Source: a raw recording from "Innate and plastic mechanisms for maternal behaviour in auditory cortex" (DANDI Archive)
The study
Pups away from the nest emit ultrasonic distress calls, and virgin female mice can learn to retrieve them while co-housed with a mother and litter. The authors imaged calcium in excitatory or inhibitory neurons of female auditory cortex during tones, recorded pup calls and tempo-morphed calls, to ask how much call sensitivity is innate and how experience and oxytocin shape it.

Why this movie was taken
It is a baseline recording from a pup-naive virgin (C57BL/6), before co-housing, for comparison with later stages in the same animal. Pup calls with changed inter-syllable intervals were played; the sound times are not stored, so no change can be tied to a sound. In vivo two-photon imaging of a calcium indicator (type not recorded) in excitatory neurons; a cell brightens as calcium rises with firing. One grey panel, 230 frames at about 3.9 per second, 0 to 58.62 s, an excerpt of raw frames 910-1143 of 1220. Running mean of 5 frames (1.3 s) blurs fast events; slight smoothing, fixed contrast, gamma 0.85, enlarged 1.5-fold. No motion or bleaching correction; fine flicker is photon noise. Scale not recorded; the picture may be rotated or mirrored.

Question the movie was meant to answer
Do excitatory cells in naive auditory cortex change brightness while tempo-morphed pup calls are played, and if so which cells, when, and how similarly across the field?

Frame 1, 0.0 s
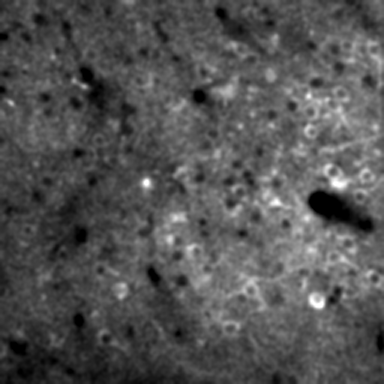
This is living auditory cortex in a virgin female with no pup experience, where excitatory pyramidal neurons carry a calcium indicator. When such a cell fires, voltage-gated channels admit calcium, which the indicator reports for a fraction of a second to seconds. Many somata appear as rings because the indicator fills the cytoplasm and stays out of the nucleus. One neuron low in the field sends out several dendrites, and the haze between cells is neuropil, the pooled signal of fine dendrites and axons. Blood vessels exclude the indicator, so the large elongated void is probably a vessel running through the plane; the small round voids may be unlabelled cells, such as interneurons or glia, or capillaries in cross-section.

In other work, excitatory cells of layer 2/3 fire sparsely, each balanced by local inhibition that shapes its tuning to sound timing. The experiment asks whether naive cells already respond to pup calls of altered tempo.

At this moment most cells sit at a dim, resting-like level, while a few are much brighter, notably a ring-shaped soma near the dendrite-bearing cell and one beside the vessel. A single frame cannot separate firing from high indicator expression or chronically raised calcium; only changes over time can.

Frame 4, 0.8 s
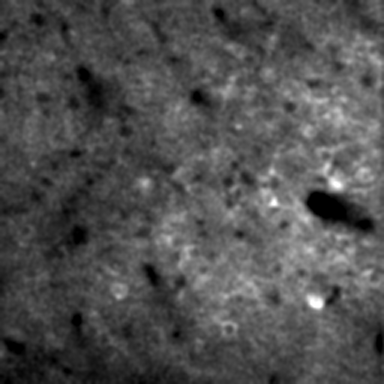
The brain has probably moved under the objective, so the plane now cuts the same neurons at a different depth; this looks like tissue motion, not a coordinated fall in firing. Ring-shaped somata fade across the field within under a second, the dendrites of the branching neuron drop out, and dark voids and cells shift slightly together in one direction. The bright soma near that neuron changes from a ring to a nearly filled disc, as expected if the plane slides off its nucleus into cytoplasm above or below. Vessels, which carry no calcium signal, shift and change outline too, and synchronized inhibition could not do that.

A likely cause is a body movement or postural shift, though the animal's behaviour is not shown. A compact bright spot left of centre, clearly smaller than the somata and so perhaps a dendrite cut across, loses almost half its excess brightness by 0.8 s. A few fine points at the upper left, some beside the thin vessel, are gone by about 0.5 s. Falling calcium in such processes cannot yet be separated from their leaving focus. The bright somata beside the vessel and near its tip persist, showing no clear new transient.

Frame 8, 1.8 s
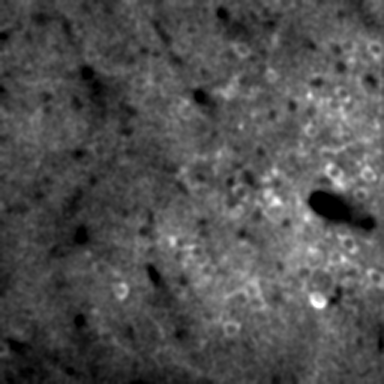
The cortex is settling back toward its earlier depth, which supports brain movement rather than a shared fall in firing. Between about 1.3 and 1.8 s, pyramidal somata above and below the large vessel regain crisp rings with dark nuclei, and the branching neuron's dendrites partly reappear. Unlabelled voids and vessel outlines sharpen and shift with them, so this simultaneous "brightening" is not a population response to calls. The running mean probably stretches a quicker movement into this gradual recovery. The return looks incomplete: the brightest soma near the branching neuron remains mostly filled, with only a hint of its nucleus.

One structure breaks the pattern. The compact spot left of centre, about half as wide as a soma and so probably a dendrite cut across, fades smoothly: its excess brightness halves roughly every 0.7 s and is near an eighth of its starting value by 1.8 s, just as the rings return. A steady fall that ignores both the loss and the recovery of focus makes calcium clearance after earlier activity the better reading, although a small remaining depth offset could still hide it. The bright spot beside the vessel also weakens as a ringed soma emerges next to it, probably because the plane now cuts these cells differently.

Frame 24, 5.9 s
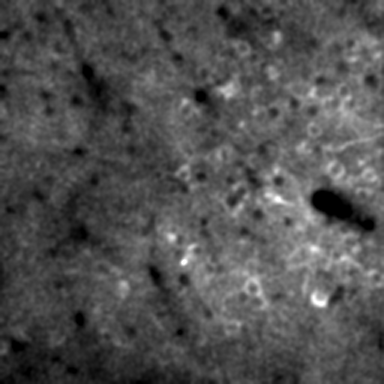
The cortex slides to another depth again, so most cells here are being exchanged rather than switching their firing. The pyramidal rings around the large vessel hold until about 3.1 s, soften from 3.8 to 5.1 s, and by 5.9 s a partly different set is sharp. The branching neuron now shows a ringed soma with a dark nucleus, a dendrite above the vessel can be followed further, and the ringed soma below the branching neuron fades. The brightest soma becomes a crescent around a dark interior, probably its nucleus, because the plane now crosses closer to its middle.

A compact cell left of the branching neuron, hardly visible at the start, has emerged by about 3 s and is brighter still by 5.9 s. It lies well below and to the right of the spot that faded by 1.8 s, so it is a different structure and says nothing about calcium there. Its stepwise gain follows the changes in depth, so a cell coming into the plane explains it best; a slow calcium rise cannot be excluded. The faded spot does not return. Nothing here is a clear, field-wide response to calls.

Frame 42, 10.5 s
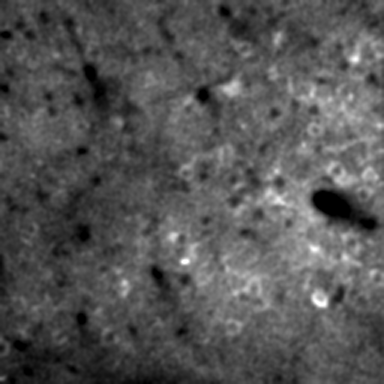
The cortex keeps shifting in depth, but one pyramidal neuron now looks like a better candidate for real firing. This compact soma, far above the large vessel near the field's edge, is dim at 8.2 and 9.0 s, brightens by 9.7 s and is brighter still at 10.5 s. Neighbouring rings are blurred at 9.7 s and sharper at 10.5 s, so its rise does not simply follow their focus, and calcium entry during a burst is plausible. A more modest brightening there near 6.7 s leaves room for a plane-related effect.

Other changes fit motion better. The soma to the right of the angular bright cell brightens at 7.4–8.2 s, then fades as the plane moves on. The brightest soma goes from crescent to nearly filled at 8.2 s, then regains its dark nucleus, while the branching neuron loses its crisp ring. Most neurons show no shared rise, so any activity here looks sparse.

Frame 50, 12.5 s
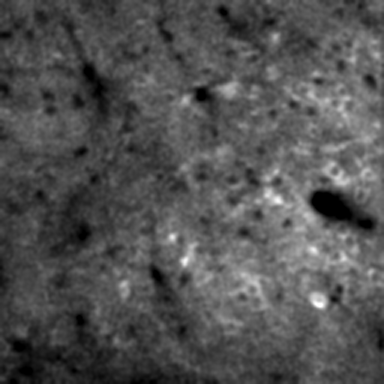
One neurite, probably a stretch of dendrite, lights up well above the large vessel, but brief brain motion explains it at least as well as calcium entry. The curved, beaded process is barely visible at 10.5 s, bright from 10.8 to 11.8 s and nearly gone by 12.3 s. That span is about as long as the running mean, so the underlying event may have lasted one or two raw frames, without the slower decay expected of a calcium transient. A dark, capillary-like streak left of the vessel strengthens around the same time, which also favours a passing depth change.

The candidate firing neuron near the field's edge fades from 10.8 s, while rings beside the vessel stay fairly sharp. This fits falling calcium after a burst, though motion remains possible. By 12.3–12.5 s the plane slips again: rings blur together, the brightest soma fills in, and unlabelled voids shift or change outline. I see no shared population response.

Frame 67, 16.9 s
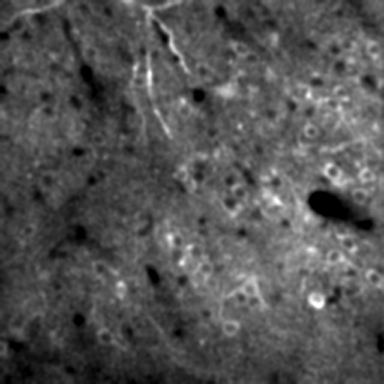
A branching set of dendrites has probably just filled with calcium, the strongest candidate for real activity so far. Between 16.1 and 16.9 s, several long, thin branches light up together at the field's upper edge, some meeting at a branch point, though nothing marked their course before. Such a shared onset would fit calcium entry throughout one neuron's arbor, driven by back-propagating spikes or a dendritic calcium spike; in layer 5 cells of awake visual cortex, apical branches of one neuron usually rise together (PMC6974354). Close to the branch point a rounded body, cut off by the field's edge, brightens in the same second. It is probably this neuron's soma, which would make the branches dendrites of a cell lying at this depth just outside the field rather than the tuft of a deeper one.

Depth change is a rival explanation, because pyramidal rings and the branching neuron's dendrites sharpen across the field at the same time. Yet the arbor brightens far more than its neighbours, and earlier sharp planes gave me no reason to note it. A gradual decay while the rings stay crisp would favour calcium. Until 16.1 s the cells mostly drift in and out of focus, with no shared population response.

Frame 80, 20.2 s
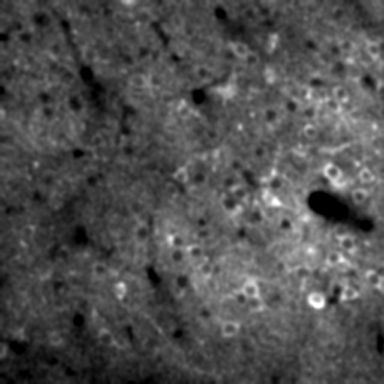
The dendritic arbor at the upper edge goes dark again, and calcium being cleared after a brief dendritic event is now clearly the better reading. The branches are brightest at 17.2–17.4 s, dim together along their visible lengths to about half by 18.2 s and a third by 18.4 s, and are nearly gone by 19 s. The pyramidal rings around the large vessel have already reached their steady outlines by 17.2 s and keep them throughout this fall, so a slide out of the plane does not explain it. The rounded body at the field's edge, beside the branch point, stays bright to about 18 s and fades more slowly, still above its later level at 20 s. That suits a soma joined to these branches, because thin processes, with much surface for their volume, usually clear calcium faster. The running mean stretches both onset and fade, so the real event was probably shorter than the 1.6 s it spends above half its peak.

Other cells do still respond to small depth changes. Over the same period the branching neuron loses its long dendrites and becomes a clearer ringed soma, and a ringed cell emerges beside the brightest soma. From about 18.4 s the plane is steadier, and most somata hold their brightness, with no shared response.

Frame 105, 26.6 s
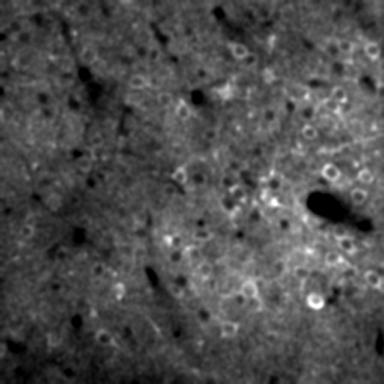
The clearest activity here is probably a brief calcium event in fine processes around the small elongated soma in the lower left of the field. At 23.6 s several sharp bright points and faint thin strands appear around that soma, though none stood out at 22.3 s and they are gone by 24.6 s. Scattered points beside short strands would fit dendrites of one active neuron crossing the plane, but I cannot tell whether they belong to this soma, whose own brightness barely changes. Rings and vessel outlines elsewhere stay much the same through the event, so tissue motion explains it less well than the earlier flashes.

The other changes fit slow depth drift. The ringed cell beside the brightest soma is lost by about 22 s, the patch against the ring above the large vessel fades, and the dendrite there can be followed further outward. Most pyramidal somata hold their brightness, so activity still looks sparse, without a shared response.

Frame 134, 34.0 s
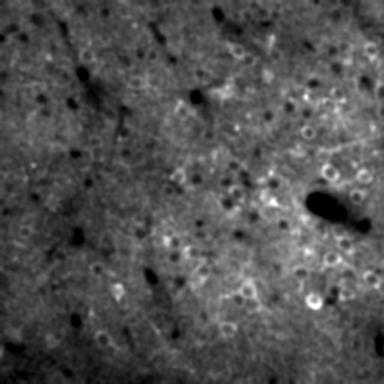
Two pyramidal neurons probably fire in this interval, giving the clearest somatic activity so far. The ringed soma just below the large vessel starts to brighten by 30.2 s, stands well above its neighbours at 31.5 s and is back near its earlier level by 32.8 s. The vessel outline and adjacent rings barely change, so calcium entry during a short burst explains this better than tissue motion. A second soma, in the dim region far to the left, emerges as a ring at about 30.2 s, is clearest at 31.5 s and then fades.

Thin processes in the lower left, one beside the narrow elongated void and another near the bottom edge, brighten at 30.2 s and weaken by 31.5 s, probably another dendritic or axonal calcium event. These near-coincident events could share an input, but without sound times that is a guess.

Most somata stay steady, so activity remains sparse. The ring emerging right of the brightest soma by 34.0 s could reflect slow depth drift.

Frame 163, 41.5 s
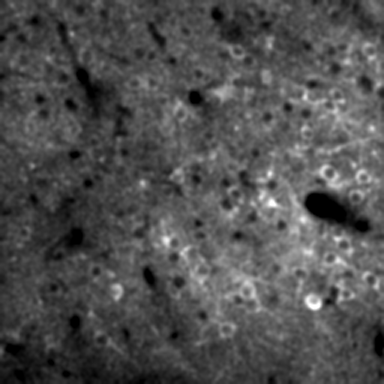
One pyramidal neuron, wedged between the large vessel and the ringed soma below it, almost certainly fires a burst, giving the strongest evidence of somatic activity so far. This cell is barely distinguishable at 34.0 and 35.3 s, rivals the brightest soma in the field at 36.6–37.4 s, keeps a bright crescent at 37.9 s and is only a faint arc by 38.9 s. Its dark nucleus shows the calcium rise is in the cytoplasm. The branching neuron blurs at 35.3 s, so the plane slips briefly, but the vessel and adjacent rings look much the same at 34.0, 36.6 and 38.9 s while this cell alone flares. The fast rise and slower fall also fit spiking followed by calcium clearance.

A second, weaker soma probably fires near 41 s. It lies among the dark voids left of and above the large vessel, where it is itself dark at rest; it turns into a ring from 40.4 s and is fading by 41.5 s, while its neighbours do not change. The compact spot left of centre rises from 40.4 s and is bright at 41.5 s, at the very place where the spot present at 0.0 s faded, so the same process is probably active again.

The immediate neighbours do not join either soma, so activity remains sparse. The thin process gradually emerging beside the vessel, and the sharper cell right of the brightest soma, fit slow depth drift.

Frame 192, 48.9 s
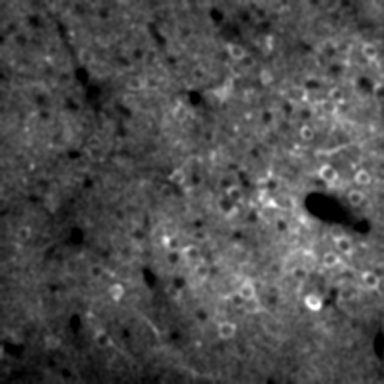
Fine processes at the upper left of the field probably undergo a brief calcium event. Several sharp points, strung out beside the thin vessel there, are absent at 45.1 s, very bright at 46.3 s, reduced to essentially one at 47.6 s and gone by 48.9 s. They do not keep strict step: the points nearest the upper edge lead, and the one furthest from it lags by about a quarter to half a second. The large vessel and surrounding somata barely move meanwhile, so calcium entering one neuron's dendrites, or an axon, where they cross the plane explains this better than brain motion. The parent cell cannot be identified.

The compact spot left of centre peaks near 42.2 s, is down to about half by 43.0 s and is lost by 44.0 s, so it too was probably a short calcium event.

I put the cell right of the brightest soma down to slow drift. It climbs to its brightest at 43.5–44.5 s and is lost by 46.6 s, so intermittent firing is plausible; but the patch against the ring above the large vessel brightens and fades over the same seconds, so a small shared depth shift may explain both. Most pyramidal somata hold steady, with no shared response. The thin process newly clear in the lower left, below the elongated void, could be drift or activity.

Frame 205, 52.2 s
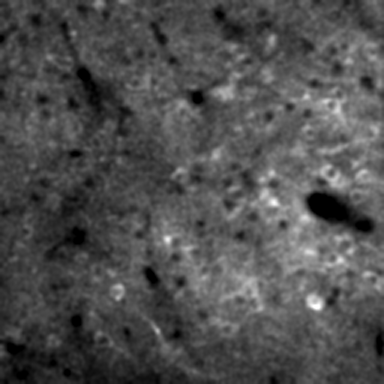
A long neurite in the lower left probably carries a calcium event, one of the clearest in a process so far. It weakens at 49.4 s, begins to return at 49.9 s, and by 50.7–51.2 s shines continuously from below the narrow elongated void to the bottom edge. The pyramidal rings and vessel outlines hardly change during this rise, so calcium entering along a stretch of dendrite, or possibly an axon, fits better than depth drift. This makes activity likelier for its earlier appearance at 48.9 s. The two lower-left segments that brightened near 30 s lie on the same course, so this is almost certainly one neurite active again about 20 s later, now more strongly. A short strand near the bottom edge, below the brightest soma, brightens at the same time, but I cannot tell whether they connect.

The neurite dims from 51.7 s and is near half its peak by 52.2 s, but the later part of its decay is hard to judge, because by 52.2 s the brain has slipped again: rings blur across the field, the branching neuron loses its outline, and vessels shift. That general fading is not a shared drop in firing.

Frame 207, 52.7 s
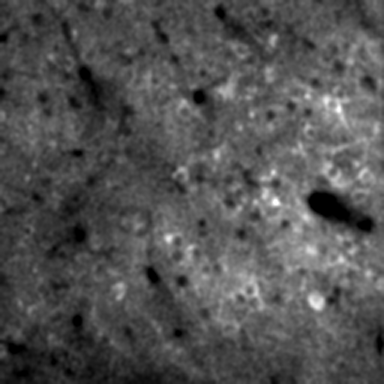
The cortex is still sliding to a new depth, so the plane is exchanging cells here more than the cells are changing their firing. The brightest soma turns from a ring with a dim centre at 52.2 s into an almost evenly filled disc at 52.7 s, as it did in earlier slips, probably because the plane has left its nucleus for cytoplasm. Meanwhile the ringed soma below the large vessel near the field's edge fades, a ring emerges beside the dark round void above centre, and the unlabelled vessel at the upper edge can be followed further.

The lower-left neurite loses its bright segment by 52.5 s and is only a trace at 52.7 s. Calcium clearance may contribute, but a thin process would also drop out of a shifted plane, so its decay cannot be timed.

The angular bright cell well above the large vessel brightens and gains a sharp, descending process. Firing is possible, but the coincident shift makes depth change likelier. I see no shared population response.

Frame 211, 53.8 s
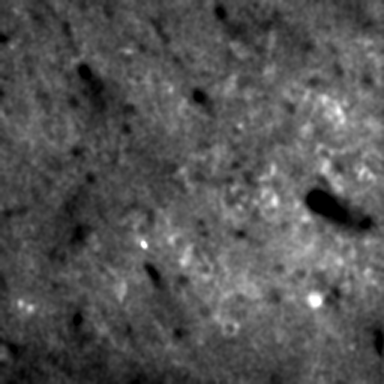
The cortex keeps moving to a depth not held at 52.7 s, so most neurons are again being exchanged rather than changing their firing. The branching neuron fades out, while the ringed soma below it, which had blurred to a faint trace by 52.7 s, regains its ring and dark nucleus by 53.8 s; the two cells lie at slightly different depths. The brightest soma shrinks to a smaller, solid disc, as if the plane were nearing the cap of that cell. The angular bright cell loses its descending process, which favours depth change over firing for its recent brightening. Unlabelled voids shift and change outline too.

Some small structures stand out against this. A pair of bright spots appears far to the lower left at 53.0 s and persists, and a compact spot just above the narrow elongated void emerges at 53.2 s and intensifies through 53.8 s. Their staggered onsets and high brightness could mean calcium entering separate processes, but bright structures sliding into the plane would look similar. Whether they fade while the depth stays steady would help decide. There is no shared population response.

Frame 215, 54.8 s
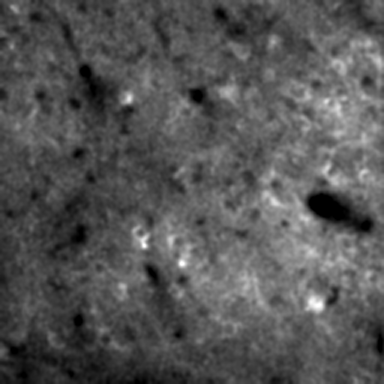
The cortex is still moving through the focal plane, so most changes again come from cells entering or leaving it. The angular bright cell above the large vessel breaks up and fades between 53.8 and 54.5 s, while other rings emerge toward the field's edge. The small ringed soma below the branching neuron's position fades, and the brightest soma becomes less compact. The large vessel, which carries no indicator, changes outline too.

The compact spot above the narrow elongated void stays bright until 54.5 s, then by 54.8 s joins a small bright loop around a dark centre. This makes a cell or its process entering the plane likelier than the isolated calcium event I suggested, although raised calcium could contribute. The pair far to the lower left dims at 54.0 s and is gone by 54.3 s, which the shift cannot separate from calcium clearance.

A soma beside the upper-left vessel appears at 54.3 s and brightens to 54.8 s, so firing or drift is possible. I see no shared population response.

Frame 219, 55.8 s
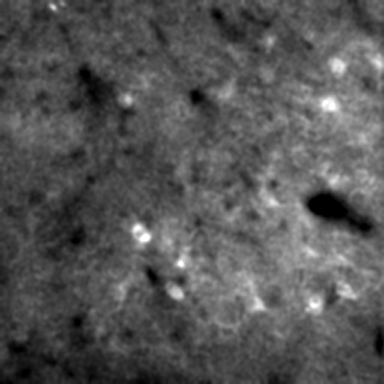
The cortex is carrying the focal plane into a further set of neurons, so the several somata appearing within this second are better explained by depth change than by the first shared response to calls. As they emerge, rings toward the field's edge dissolve, small unlabelled voids fade, and the large vessel's separate end merges into a continuous taper, none of which firing could produce.

One cell shows the slide well. A thin process left of the brightest soma is visible first, then its lower end widens into a triangular soma by 55.3–55.8 s. This is probably a pyramidal neuron crossed from apical dendrite toward its body, which would mean the plane is moving deeper. The loop above the narrow void thickens into two bright lobes around a dark centre, supporting a cell rather than an isolated calcium event.

Two smooth, bright somata above the large vessel could also be active. Paired points at the upper-left edge appear at 55.5 s and strengthen by 55.8 s, so a local calcium event there is possible.

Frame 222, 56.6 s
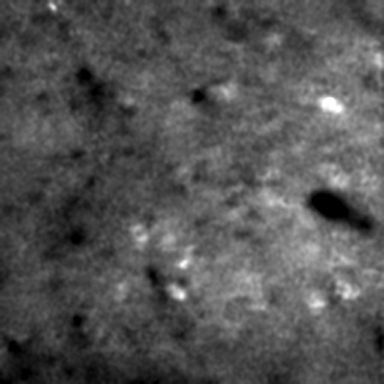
The cortex is still sliding through the focal plane, so most cells are leaving it rather than falling silent together. The upper of the two smooth somata above the large vessel dims by 56.1 s and is almost gone by 56.6 s. The soma beside the upper-left vessel and the two-lobed cell above the narrow void also fade, while thin, unlabelled vessel streaks near the upper edge blur away, which reduced firing could not cause.

The lower smooth soma goes the other way: it brightens and lengthens by 56.1 s and stays bright through 56.6 s. Calcium entry during firing is possible, but its changing outline suggests that the plane is also crossing more of the cell, or a second one against it.

The triangular soma fades without showing a dark nucleus, which weakens my inference that the plane was moving deeper. The paired points at the upper-left edge shrink to essentially one, compatible with a brief calcium event or drift. I see no shared population response.

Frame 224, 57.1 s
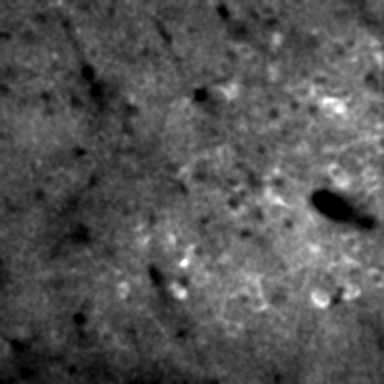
The cortex is settling at a steadier depth, so neurons across the field regain their outlines together without evidence of shared firing. Between 56.8 and 57.1 s, a soma just above the large vessel resolves into a ring. Another near the field's edge below it gains a bright rim around a dimmer interior, probably its nucleus. A pointed cell beside the vessel's blunt end sharpens along its tapering process. Many small dark spots, probably nuclei, unlabelled cells or capillaries, appear at the same time.

The unlabelled vessel at the upper left can again be followed toward the edge, and a capillary-like streak nearby returns. I treated the general blurring at 56.6 s mainly as cells leaving the plane; this quick return suggests that it partly came from the running mean mixing several depths.

The smooth soma far above the large vessel dims and becomes uneven, which favours a changing cross-section, although falling calcium could contribute. The points at the upper-left edge disappear, but clearance and drift remain inseparable.

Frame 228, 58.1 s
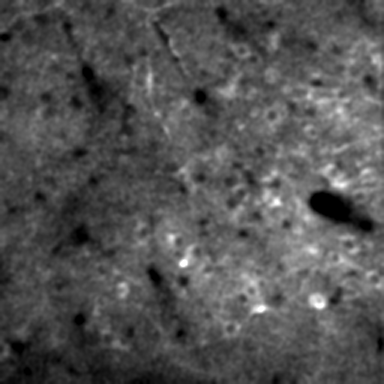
The branching arbor at the upper edge probably takes up calcium again here, against a cortex still shifting in depth. A short strand between the two thin vessels is faint at 57.9 s and distinct by 58.1 s, when beaded segments beyond it, others beside the second vessel and fine branches meeting at the upper edge also stand out. They follow the same course as the arbor that lit up at 16.9 s, so this is almost certainly the same set of branches. A depth change could help to bring them in, but similar planes showed these rings for half a minute without any sign of the arbor, so calcium entry is likelier. No decay is visible yet.

Elsewhere the plane is exchanging cells. The smooth soma far above the large vessel breaks into fine streaks, the bright cell beside the narrow void is lost, and faint rings emerge well above the large vessel and near the bottom. So the plane had not fully settled at 57.1 s. A compact body in the branching neuron's region brightens steadily from 57.3 s, in the place where the triangular soma stood at 55.8 s, so it is probably that cell returning; firing or a new cross-section could explain its rise. There is still no shared population response.

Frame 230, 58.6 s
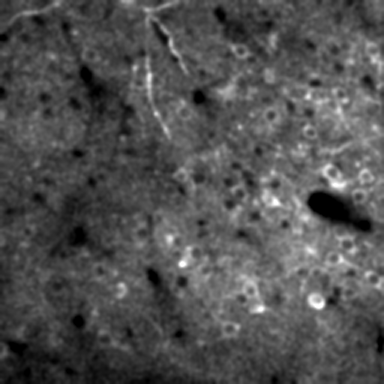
A branching dendritic arbor near the upper edge continues to brighten and probably fills with calcium. Branches meeting there, including one beside the second thin vessel, strengthen together, while the strand between the vessels becomes an almost continuous process. A thin process at the upper-left edge brightens in step, as it did at 16.9 s, and so does the rounded body cut off by the field's edge beside the branch point, probably the parent soma. Back-propagating spikes or a dendritic calcium spike could produce this shared rise, and the matching course makes it a repeat of the event at 16.9 s.

Depth remains a weaker rival explanation, because the cortex settles at the same time: pyramidal somata around the large vessel regain dark nuclei, the brightest soma shows a dimmer interior, and a dendrite above the vessel becomes traceable. Yet these same cells were in focus from about 19 to 52 s while the arbor stayed dark, so refocusing alone would not light it. The recording ends before any decay can be seen.

The many rings sharpening together do not show a population response. Across this excerpt, the likely activity in these naive excitatory cells stays sparse, and its relation to pup calls cannot be judged without sound times.

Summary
In naive auditory cortex, excitatory neurons turn spiking into calcium entry, which the indicator reports in somata and neurites before pumps and exchangers clear it. Over this minute most pyramidal somata stay near a steady level, and a few cells and processes probably flare alone. A ringed soma below the large vessel and another far to its left brighten at 30.2–31.5 s and recover by 32.8 s. A cell wedged beside the first flares at 36.3–37.9 s and fades by 38.9 s, and a weaker soma forms a ring near 41 s. Fine processes brighten near 23.4 and 46.5 s. A compact spot fades from 0.0 s and flares again at 42.2 s, and one lower-left neurite lights up at 31 and again at 51 s. A branching arbor at the upper edge fills with calcium at 16.1–18.4 s and again from about 57.9 s to the end.

The larger change is mechanical. The brain is unsettled for the first 17 s, with repeated slips through the focal plane, steady from about 18 to 52 s, and then makes its largest excursion from 52 to 57 s, so rings and unlabelled vessels blur or shift together. Many of the same rings are recognisable at 0.0, 41.5 and 58.6 s, so the tissue returns close to its starting depth.

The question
The movie answers partly. Some excitatory cells do change brightness during the call-playing session: the wedged neuron, peaking at 37.4 s, is the best case, and the soma below the vessel, peaking at 31.2 s, the next. Both flare while adjacent rings and the vessel outline stay steady. The arbor's fall from 17.4 s and the processes at 46.5 and 51 s are also good candidates.

The changes are dissimilar across the field: a few cells at different times, with no convincing shared response. This fits the sparse firing measured in awake rat auditory cortex, where under 5% of neurons are strongly driven at any instant (PMC2214813). The field-wide loss of rings near 12.5 and 53–57 s is motion, and could hide real responses. Without sound times, whether any event was evoked by calls, or depended on tempo, cannot be judged at all.

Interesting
1. The same upper-edge arbor lights up twice, about 41 s apart, and again in another recording of this field in the same mouse. Its first fade happens while nearby rings hold still, so I am confident of calcium entry. A rounded body at the field's edge brightens with it and dims more slowly; it is probably the parent soma, which makes a deep cell's apical tuft less likely. Both onsets follow the end of a bout of brain motion, so arousal could contribute, or this could be chance. Imaging a slightly shifted field together with the animal's movement would test both.

2. Around 30–31 s, two distant somata and the lower-left neurite brighten within about half a second of each other while others stay silent. They could share an input, or this could be chance; when the neurite fires again at 51 s, neither soma joins, so my confidence is low. Unaveraged, motion-corrected traces over many trials, aligned to sound and movement, would show whether they co-fire.

3. The soma near the branching neuron stays the brightest somatic signal through most of the movie, without a clear transient. High indicator expression, chronically raised calcium or poor cell health could cause this; I cannot choose. Calcium-independent (isosbestic) excitation and repeated imaging across days would help.

